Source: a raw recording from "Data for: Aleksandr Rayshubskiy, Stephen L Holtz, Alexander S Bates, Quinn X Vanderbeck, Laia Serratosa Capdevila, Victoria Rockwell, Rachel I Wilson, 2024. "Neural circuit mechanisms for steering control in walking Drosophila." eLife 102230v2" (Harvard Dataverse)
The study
The deposit includes 177 two-photon imaging trials of the Drosophila central complex, from four experimental and four control flies. From file labels, the experimental flies are inferred to carry GCaMP6f in E-PG compass neurons and the ATP-gated channel P2X2 in P-EN1 neurons; controls lack the P-EN1 driver.

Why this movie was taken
It is one trial of that collection, from an experimental fly, not chosen for its content. The fly is inferred to be tethered on a ball; walking is not shown. Top: green is channel 1 (inferred GCaMP6f), magenta the red detector (source unknown). Bottom: green dF/F of the same field, black-red-yellow-white for 0 to 1.2, relative to each pixel's 20th percentile. 250 frames, 0.2421 s each, 0 to 60.5 s. Inferred pump puffs (presumably ATP; dose and site unrecorded) at 3.8, 14.1, 15.6, 15.9, 33.0, 42.1, 46.5 and 55.7 s. Each frame averages 3 volumes of 16 planes, so depths overlap; smoothed, no motion correction, so brain movement can alter dF/F. Neuropil unnamed (possibly ellipsoid body, oblique), orientation and scale unknown.

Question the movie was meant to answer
Does the green signal change in level or position over the trial, where, and does any change relate in time to the puffs?

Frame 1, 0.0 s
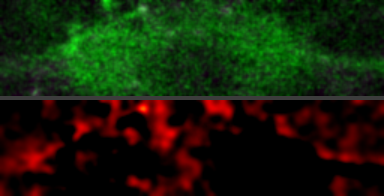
E-PG compass neurons, the presumed GCaMP6f carriers, hold the fly's sense of heading. From other work, their arbors tile the ellipsoid body in wedges, and recurrent excitation plus broad inhibition confines activity to one bump that moves as the fly turns. P-EN1 neurons receive E-PG output in the protocerebral bridge, combine it with turning signals and project back to the ellipsoid body with a shift, pushing the bump around. Flies lack native P2X receptors, so ATP should open P2X2 cation channels only in the P-EN1 cells that express them and depolarise those cells. The trial thus asks whether driving P-EN1 displaces or changes compass activity.

No puff has arrived yet; the first is listed at 3.8 s. GCaMP fills two broad flanks of neuropil around a dimmer centre, plausibly an obliquely viewed ring. That brightness mostly reflects resting calcium and arbor density, because much of both flanks sits near its own low baseline in dF/F, one of them almost entirely. Modest elevations are scattered between the flanks and beyond their outer edges, some where dim signal makes noise or brain movement a likely cause. No compact bump stands out, so the compass activity is probably weak now, or blurred by overlapping depths.

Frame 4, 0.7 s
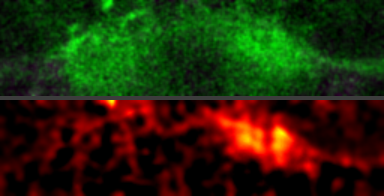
E-PG neurons on one side of the neuropil have become active together, about three seconds before the first listed puff, so this is ongoing compass activity, not a response to ATP. GCaMP rises in the flank that started almost entirely at baseline: little has changed by 0.2 s, a patch is clear at 0.5 s, and by 0.7 s it is stronger and broader, with dF/F well above anything in the opposite flank. That growth over a few hundred milliseconds suits spiking-driven calcium entry reported by GCaMP6f.

Brain movement could contribute, since fine processes by the other flank also shift in appearance, but the rise fills one flank and is visible in the raw signal too. It probably marks a bump forming or strengthening there, perhaps as the fly turns or starts walking, which cannot be checked here. The two peaks may be one bump split by noise or overlapping depths. Spontaneous changes this large set the standard any puff effect must beat.

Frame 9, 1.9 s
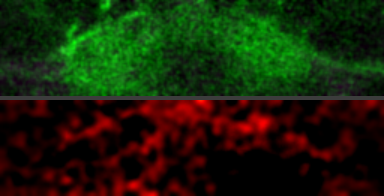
The E-PG burst ends as a transient lasting roughly a second, fading in place rather than travelling round the ring. GCaMP in the active flank peaks at about 1.0 s, when the two peaks nearly merge, favouring one broad bump over two. By 1.2 s dF/F has dropped sharply, then it declines more slowly and unevenly to weak, scattered elevations by 1.9 s. The opposite flank never develops a comparable patch; slight rises there and between the flanks are close to flicker.

Firing has probably fallen in these neurons, letting calcium clear. The steep drop within one frame is at the fast end for GCaMP6f, so tissue moving out of the imaged depths may add to it. In other work the bump weakens when flies stop walking, a plausible but untestable cause here; a bump moving into poorly resolved wedges is another. No puff has occurred, so compass activity can both rise and collapse without ATP.

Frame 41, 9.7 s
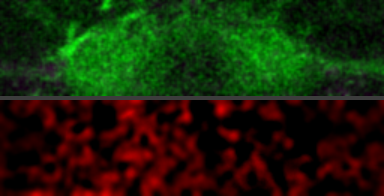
E-PG activity stays weak and scattered through most of this stretch, with one brief, organised change straight after the first listed puff at 3.8 s. By 4.1 s GCaMP dF/F rises along the lower edge of the flank that burst earlier, peaks there at about 4.4 s and is nearly gone by 6.1 s, while the region above sits at baseline. This reverses the pattern at 1.9 and 3.2 s. The later upper rise at 8.5 s is weak and has broken up by 9.7 s.

One reading is that ATP depolarised P-EN1 neurons, which excited E-PG arbors in neighbouring wedges until ATP cleared or inhibition reset the bump. In other work, driving P-EN cells does raise calcium in E-PG neurons (PMC5440168). Displaced tissue is a weaker explanation, because the fine processes beside both flanks hold still and the opposite flank keeps its brightness. A turn by the fly at the moment of the puff could also move the bump, and walking is not shown. Since a larger change arose without ATP, one coincidence is only suggestive.

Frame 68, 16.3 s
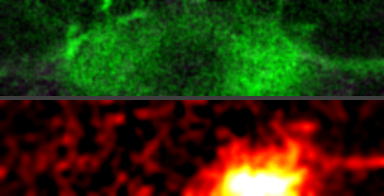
E-PG neurons in the flank that burst earlier now give two far stronger responses, one after the 14.1 s puff and one after the pair at 15.6 and 15.9 s. That flank lies near baseline for most of the run-up, apart from a weak upper rise near 13.1-13.9 s that is gone at the first of these puffs. By 14.3 s GCaMP dF/F starts up along the lower edge, peaks at about 14.8 s and has largely subsided by 15.5 s, with the tissue above at baseline, repeating the split near 4.4 s at a similar delay. The edge fires again at 15.8 s and exceeds the scale by 16.3 s, when the middle of the flank has joined in but the upper part remains low.

ATP probably depolarised P-EN1 neurons, which excited E-PG arbors in particular wedges; recurrent excitation may then have widened the bump upward. The opposite flank gains no patch, as broad inhibition would predict. The repeat strengthens the puff link. Movement is a poor explanation, since fine processes beside both flanks hold still and the responding tissue brightens strongly in the raw signal. The two later puffs are too close together to separate from each other.

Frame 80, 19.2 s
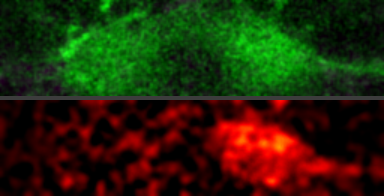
E-PG neurons in the responding flank reach their strongest activity at about 16.8 s, roughly a second after the closely spaced puffs at 15.6 and 15.9 s, then wind down without crossing to the opposite flank. GCaMP dF/F first spreads from the lower edge through most of the flank, then falls stepwise to a modest level by 18.7 s. This outlasts the spontaneous burst near 1 s, and two seconds is long for GCaMP6f decay alone, so firing probably tapers as ATP clears or P-EN1 drive fades.

A lateral process rises and fades with the flank, probably a neurite sharing its calcium signal. The opposite flank stays near baseline, consistent with a single bump confined by inhibition.

Over the same seconds the activity migrates up the flank, from strongest at the lower edge at 16.8 s to weighted toward the upper and middle flank at 19.2 s, with no new puff. The bump is probably drifting back toward the wedges it occupied before ATP arrived. The landmarks on both sides barely move, so tissue displacement does not account for this. The fly may have turned, or a heading cue may have pulled the bump back.

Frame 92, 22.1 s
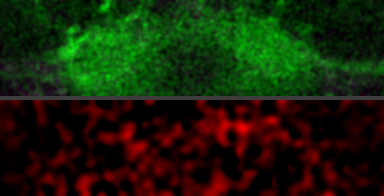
E-PG neurons in the same flank build a second strong bout of activity with no new puff, then fall silent within about half a second. GCaMP dF/F spreads across the flank by 20.2 s, peaks at about 20.4 s, nearly five seconds after the last puff, and stays high to about 21.1 s. It then contracts toward the upper inner part by 21.6 s and is near baseline at 22.1 s.

Renewed growth argues against calcium simply decaying, so the earlier wind-down was a lull rather than the end of the activity. Recurrent excitation probably sustained the bump, perhaps boosted by walking or turning; lingering ATP is possible but need not be invoked. The bout stays centred on the upper and middle flank, where the bump had drifted, and does not go back to the lower edge that followed the puffs.

The opposite flank gains no matching patch, so the bump probably collapsed rather than jumped there. The raw signal dims too. Half a second is fast for GCaMP6f clearance, but the fine processes stay put at 22.1 s, so the neurons probably stopped firing abruptly.

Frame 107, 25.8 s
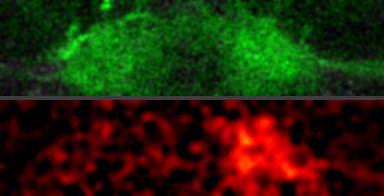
E-PG neurons in the same flank stay quiet for about two seconds, then ignite again with no puff for nearly ten seconds. Weak GCaMP elevations there do not persist through 24.5 s; by 25.3 s dF/F has risen across the flank, and by 25.8 s it fills most of it at a moderate level, brightening the raw signal too. The opposite flank stays weak, so this is again one-sided.

Renewed firing probably rebuilt the bump through recurrent excitation. Its return to the same side suggests a heading kept below detection, or a fly still facing the same way; a visit to poorly resolved wedges is also possible. Residual ATP seems a less likely trigger this late, but cannot be excluded.

At 23.8 s a small patch flickers along the lower edge without any puff, while the fine processes hold still. It is much weaker than the edge response after the 14.1 s puff and does not build, so it shows that these wedges can be faintly active on their own without matching the pattern that followed ATP.

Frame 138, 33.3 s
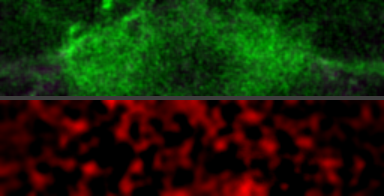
E-PG neurons in the same flank sustain activity for about six seconds without a new puff, then lose it within one frame of the 33.0 s puff. GCaMP dF/F sinks to a modest level by 28.2-29.6 s without disappearing, regrows abruptly at about 30.2 s, and peaks twice, near 30.4 and 31.3 s. The lateral process rises too, while the opposite flank stays weak. Recurrent excitation probably keeps one bump alive through the dip, its strength perhaps following walking. As it fades again the bump creeps upward, until at 32.7-33.0 s it occupies only the upper flank and the lower edge is at baseline. The landmarks hold still, so this looks like a real drift of the bump. A lower-edge patch at 28.4 s, by contrast, coincides with a brief jolt of the brain.

A moderate bump is still present in the upper flank at 33.0 s. By 33.3 s nearly the whole flank is at baseline, except for a small lower-edge patch in the same place as those at 4.4 and 14.8 s. The steep loss thus comes with the puff, although the bump had been weakening beforehand. ATP-driven P-EN1 cells may have begun to displace it, with inhibition clearing the old wedges first; no compact patch has formed elsewhere yet.

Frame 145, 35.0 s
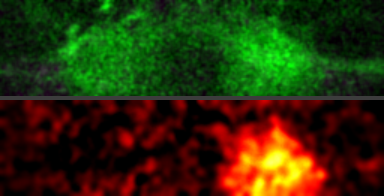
E-PG activity, silent just after the 33.0 s puff, restarts along the flank's lower edge and then spreads back through the flank. GCaMP dF/F is strong at that edge by 33.5 s and stays there through 34.3 s, while the tissue above goes uniformly dark. Activity moves upward by 34.5 s and fills most of the flank by 35.0 s, brighter in raw signal too. The opposite flank remains weak.

This resembles the sequence after the 14.1 s puff. ATP-driven P-EN1 cells probably pushed the bump from the upper flank into lower wedges while inhibition silenced those it left, with the bump returning as the drive faded. The jump is the more telling because the lower edge had been at baseline just before the puff.

Displaced tissue fits poorly. The lateral process, the fine processes beside both flanks and the opposite flank all hold still, while within the flank the raw signal dims above and brightens below. A turn by the fly, prompted by the puff, could move the bump in a similar way and cannot be checked here. The later flank-wide brightening may be the returning bump or another spontaneous bout.

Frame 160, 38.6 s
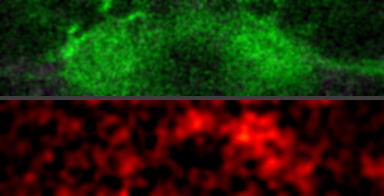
E-PG neurons in the same flank let their activity run down over about three and a half seconds, with two partial rebounds and no new puff. GCaMP dF/F drops by 35.5 s and further by 36.2 s, regains strength in a diagonal band across the flank at 36.7-36.9 s, sags, recovers again at about 38.1-38.4 s, then weakens to a modest level at 38.6 s. The rebounds rule out simple calcium clearance after one burst, so firing probably continues, with recurrent excitation topping up a fading bump as walking or turning varies. The opposite flank stays weak throughout.

Over this stretch the weight of activity moves from the middle and lower flank to the upper inner part, where what remains lies at 38.6 s, with a separate faint patch between the flanks. The bump is probably drifting back up, as it did after the earlier puffs, and may be edging into neighbouring wedges, but the separate patch is new, weak and not yet sustained. At 37.4 s activity sits lower, under a dark rim, while the lateral process sharpens, which marks a brief jolt of the brain without a puff.

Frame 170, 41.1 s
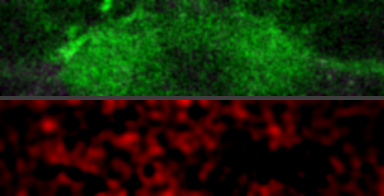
E-PG activity in the responding flank nearly shuts off, makes one modest, brief recovery, and shuts off again, all without a puff. GCaMP dF/F falls to scattered, near-baseline levels by 39.1 s, begins regrowing in the middle of the flank by about 40.3 s, and forms one compact patch at 40.6 s, well short of the earlier bouts. By 41.1 s the middle and lower flank sits at baseline. Recurrent excitation probably rebuilt a weak bump that it could not sustain, perhaps because the fly had little walking or turning drive.

The patch between the flanks has vanished by 39.1 s, so it gives no support to a bump entering those wedges. A faint lower-edge patch at 39.1 s barely exceeds the flicker seen there at other quiet times, so it is not comparable with the edge responses that followed the puffs. The fine processes stay still through both drops, so these are probably real losses of firing.

The opposite flank shows only diffuse, weak elevations at 41.1 s, no clear bump, so compass activity is low about a second before the 42.1 s puff.

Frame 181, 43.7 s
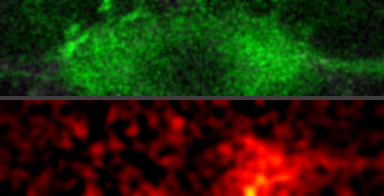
E-PG activity in the responding flank jumps to its lower edge soon after the 42.1 s puff, then spreads back up. Before the puff, a weak elevation re-forms in the upper and middle flank by 42.0 s, and it is still diffuse at 42.3 s. By 42.5 s GCaMP dF/F has risen sharply along the lower edge, and by 42.8 s it nears the top of the scale there while the tissue above goes dark. The split persists, weaker, at 43.2 s, and activity extends back into the middle flank by 43.7 s.

ATP-driven P-EN1 cells probably pushed excitation into neighbouring wedges while inhibition silenced those above, until the drive faded. The sequence closely repeats those after 14.1 and 33.0 s, with the same delay of a fraction of a second, and here it appears although the bump before the puff was weak. P-EN1 drive may therefore create activity in those wedges as well as move a bump already present.

The fine processes beside both flanks and the lateral process barely move, and the opposite flank keeps its brightness, so displaced tissue is an unlikely cause. A turn by the fly at the puff remains possible.

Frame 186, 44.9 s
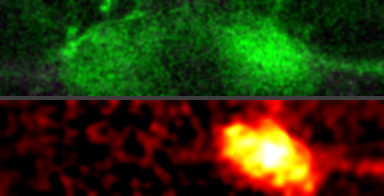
E-PG neurons in the responding flank pass from a modest recovery into one of the trial's strongest bouts, nearly three seconds after the 42.1 s puff. GCaMP dF/F is still weighted to the lower edge at 44.0 s, works through the middle flank by 44.7 s, then leaps past the scale within one frame, with the raw signal brightening too. By then its weight has moved up to the middle and upper flank. Such a late, steep rise suggests recurrent excitation igniting the returning bump, perhaps helped by walking or rebound as P-EN1 drive fades. The opposite flank stays near baseline, consistent with one bump confined by inhibition.

Flank-wide bursts also followed the lower-edge phase after the 15.6-15.9 s pair and the 33.0 s puff, though not after 3.8 s, and similar bouts arose without puffs.

At 44.2 s fine processes on both sides gain dF/F along their edges, because the whole brain jolts for about one frame. This comes two seconds after the puff and has settled before the final brightening, so movement explains neither the earlier lower-edge shift nor this bout.

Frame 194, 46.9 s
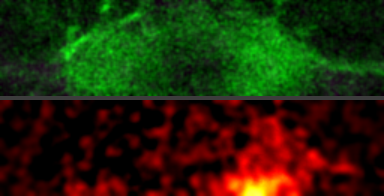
E-PG neurons in the responding flank hold a strong bump for over a second, then lose it from the upper and middle flank to the lower edge just after the 46.5 s puff. GCaMP dF/F stays near or past the top of the scale from 45.2 to 46.4 s, apart from a brief dip at 45.7 s, probably sustained by recurrent excitation, and the bump creeps upward until the lower edge is at baseline. It is weaker but still in place at 46.7 s; by 46.9 s the middle has fallen to a modest level while the lower edge is strongly active.

This puff catches a bump at full strength, unlike the one at 42.1 s, yet the outcome is similar. ATP-driven P-EN1 cells probably excited neighbouring wedges while inhibition cut the original ones.

So large a loss within one frame is fast for GCaMP6f clearance, which suggests that firing in the original wedges stopped abruptly. The landmarks on both sides have hardly moved at 46.9 s, and the opposite flank is as bright as before, so displaced tissue cannot supply much of the exchange.

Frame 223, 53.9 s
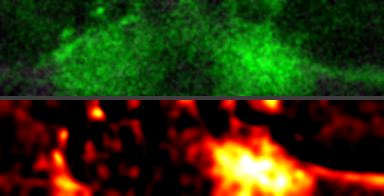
E-PG neurons in the responding flank let the bump run down after the 46.5 s puff, then reignite it past the top of the scale with no new puff. GCaMP dF/F at the lower edge peaks at about 47.1 s and is still weighted there at 48.1 s, weak by 49.3 s, moderately back across the flank at 50.5 s, and low again through 52.7 s. The flank-wide bout seen after the 42.1 s puff therefore does not follow promptly here, so it is not a reliable sequel to the lower-edge phase. What activity remains at 51.5 s is still weighted to the lower edge, as though the bump had not fully returned, or another weak bump had formed there without new ATP.

The surge at 53.9 s comes over seven seconds after the puff, favouring recurrent excitation over lingering ATP. The brain clearly moves too: opposite-side fine processes are displaced downward and their edges gain dF/F, as does the lateral process. Similar brief jolts at 47.4 and 48.8 s came after the bump had already shifted. The jolt at 53.9 s carries the activity toward the lower edge and inflates the change, but the broad raw brightening in one flank suggests real activity. The fly may have begun walking or struggling, which could both move the brain and strengthen the bump.

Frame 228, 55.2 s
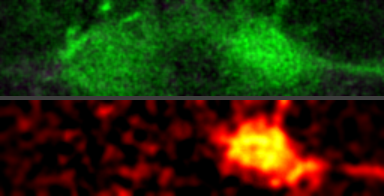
E-PG neurons in the responding flank now hold a strong bump for over a second, with no new puff and more than eight seconds after the last one. GCaMP dF/F is still near the top of the scale at 54.2 s, when the brain has largely settled, dips by 54.4 s, then recovers at 54.7 s and stays high across the upper and middle flank through 55.2 s. Recurrent excitation probably sustains this firing, since calcium left over from one burst should not rebound.

The displaced-looking edges on the opposite side fade by 54.2-54.4 s, yet the bump persists. This strengthens the case that the 53.9 s surge was real activity, with movement inflating its peak and pulling it downward. The lowest tissue goes on losing signal after the brain has settled, while the upper flank gains, so the bump itself is probably drifting up the flank, much as it did before the 33.0 and 46.5 s puffs.

The opposite flank shows only weak, scattered elevations. The 55.7 s puff should therefore meet a strong, one-sided bump if it lasts another half second.

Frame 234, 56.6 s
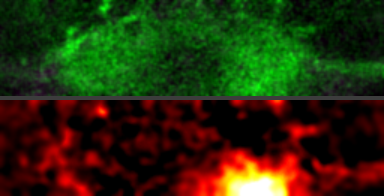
E-PG neurons in the responding flank carry a full-strength bump into the 55.7 s puff, then hand it to the lower edge in one of the trial's clearest puff-linked shifts. GCaMP dF/F peaks in the upper and middle flank at 55.6 s and is still there at 55.9 s. By 56.1 s it has dropped steeply in the upper flank and appeared along the lower edge, which exceeds the scale by 56.4-56.6 s while the upper flank falls to baseline.

ATP probably depolarised P-EN1 cells, which excited neighbouring wedges while inhibition silenced the original ones. The lower edge keeps gaining, in raw signal too, after most of the loss above, which suits newly recruited firing better than one rigid displacement.

The loss is fast for GCaMP6f clearance, but the landmarks hold still through 56.4 s, so abrupt silencing is more likely than movement. A slight shift of the brain at 56.6 s, with faint elevations at the opposite flank's outer edge, comes after the exchange is complete. The lower edge meets the field boundary, so the bump's true centre may lie outside view.

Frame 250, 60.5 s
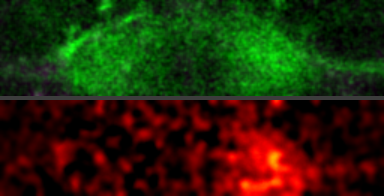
E-PG neurons along the lower edge lose much of their puff-linked activity within a second, and modest activity then works back up the flank. GCaMP dF/F falls from past the scale to a moderate lower-edge band by 57.3 s, lingers there through 57.8 s, reaches the middle flank by 59.6 s and covers much of the flank at 60.5 s, with no strong bout before the trial ends. P-EN1 drive probably faded as ATP cleared, letting the bump return toward its earlier wedges, as after 42.1 s. The return is incomplete, since the lower edge is still about as active as the middle at the end.

At 58.3-58.6 s, dark rims and a brightened lateral process mark a brief brain jolt, so the middle patch then is unreliable; the later spread, after those signs fade, is more convincing.

Across the trial, strong activity stays in one flank. A lower-edge shift follows every isolated puff and the close pair within about half a second, without matching tissue movement, whereas flank-wide bouts also arise without puffs. P-EN1 drive is therefore the likeliest cause of the shifts, with a puff-triggered turn by the fly the main alternative that this trial cannot exclude.

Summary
E-PG compass neurons hold heading as one bump of activity in a ring, kept alive by recurrent excitation and confined by inhibition. P-EN1 neurons normally push that bump as the fly turns; here ATP should drive them artificially through P2X2. These mechanisms come from other work (PMC5440168 for the P-EN to E-PG drive), since the movie shows only GCaMP. Activity was weak at 0.0 s, then rose in one flank near 1.0 s, before any puff. Strong bouts in that flank followed near 16.8, 20.4, 30.4-31.3, 35.0, 45-46 and 54-55.6 s, some many seconds after ATP, while the opposite flank never formed a comparable patch. After every isolated puff and the close pair, activity moved to the flank's lower edge within about half a second: weakly by 4.1 s, then by 14.3, 15.8, 33.5, 42.5, 46.9 and 56.1 s. Between puffs it drifted back up over seconds, for example by 19.2, 35.0, 44.9 and 55.2 s, giving position a sawtooth course. P-EN1 drive probably displaced the bump each time; the brain's brief jolts fell at other moments.

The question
Yes for position, poorly for level. The signal changes in level nearly always in one flank, and changes in position between that flank's upper or middle part and its lower edge. Flank-wide bouts at 1.0, 20.4, 30.4 and 53.9 s had no puff in the preceding four seconds or more. The lower-edge rise, by contrast, followed each puff onset, by more than any of 5000 sets of random times. Only the puffs at 15.6 and 15.9 s cannot be separated from each other. Weak lower-edge patches at 23.8, 39.1 and 51.5 s lacked a recent puff. Landmarks on both sides stayed still during the shifts and the opposite flank kept its brightness, so tissue displacement is unlikely. Single trials from two other flies with P-EN1 drive also showed puff-locked relocation, whereas single trials from two controls lacking the driver showed none beyond chance. That favours P-EN1 drive, but few trials were compared, and a puff-triggered turn cannot be excluded without walking data.

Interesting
1. The bump drifted back after each strong shift (19.2, 35.0, 44.9 s, partly by 60.5 s). The fly may have steered back toward its earlier heading, or a visual cue may have reset the compass. Confidence is high for the return, low for the cause. Test by aligning bump position with ball rotation, and by repeating puffs in darkness and with a rotated cue.

2. Bouts ignited and collapsed abruptly without puffs (22.1, 30.2, 53.9 s). Compass gain may follow walking or arousal. Confidence is high that level fluctuates, low about why; brain movement exaggerates the jump at 53.9 s but not the collapse at 22.1 s. Test by aligning motion-corrected dF/F with ball velocity.

3. After the 42.1 s puff the lower edge lit up although the bump beforehand was weak, and at 56.1-56.6 s it kept gaining after most of the loss above. P-EN1 drive may recruit new wedges as well as shift an existing bump, while inhibition silences the old ones. Confidence is low, because that edge meets the field boundary. Test with faster, wider volumes, a calcium-independent structural marker, saline puffs and more control flies.

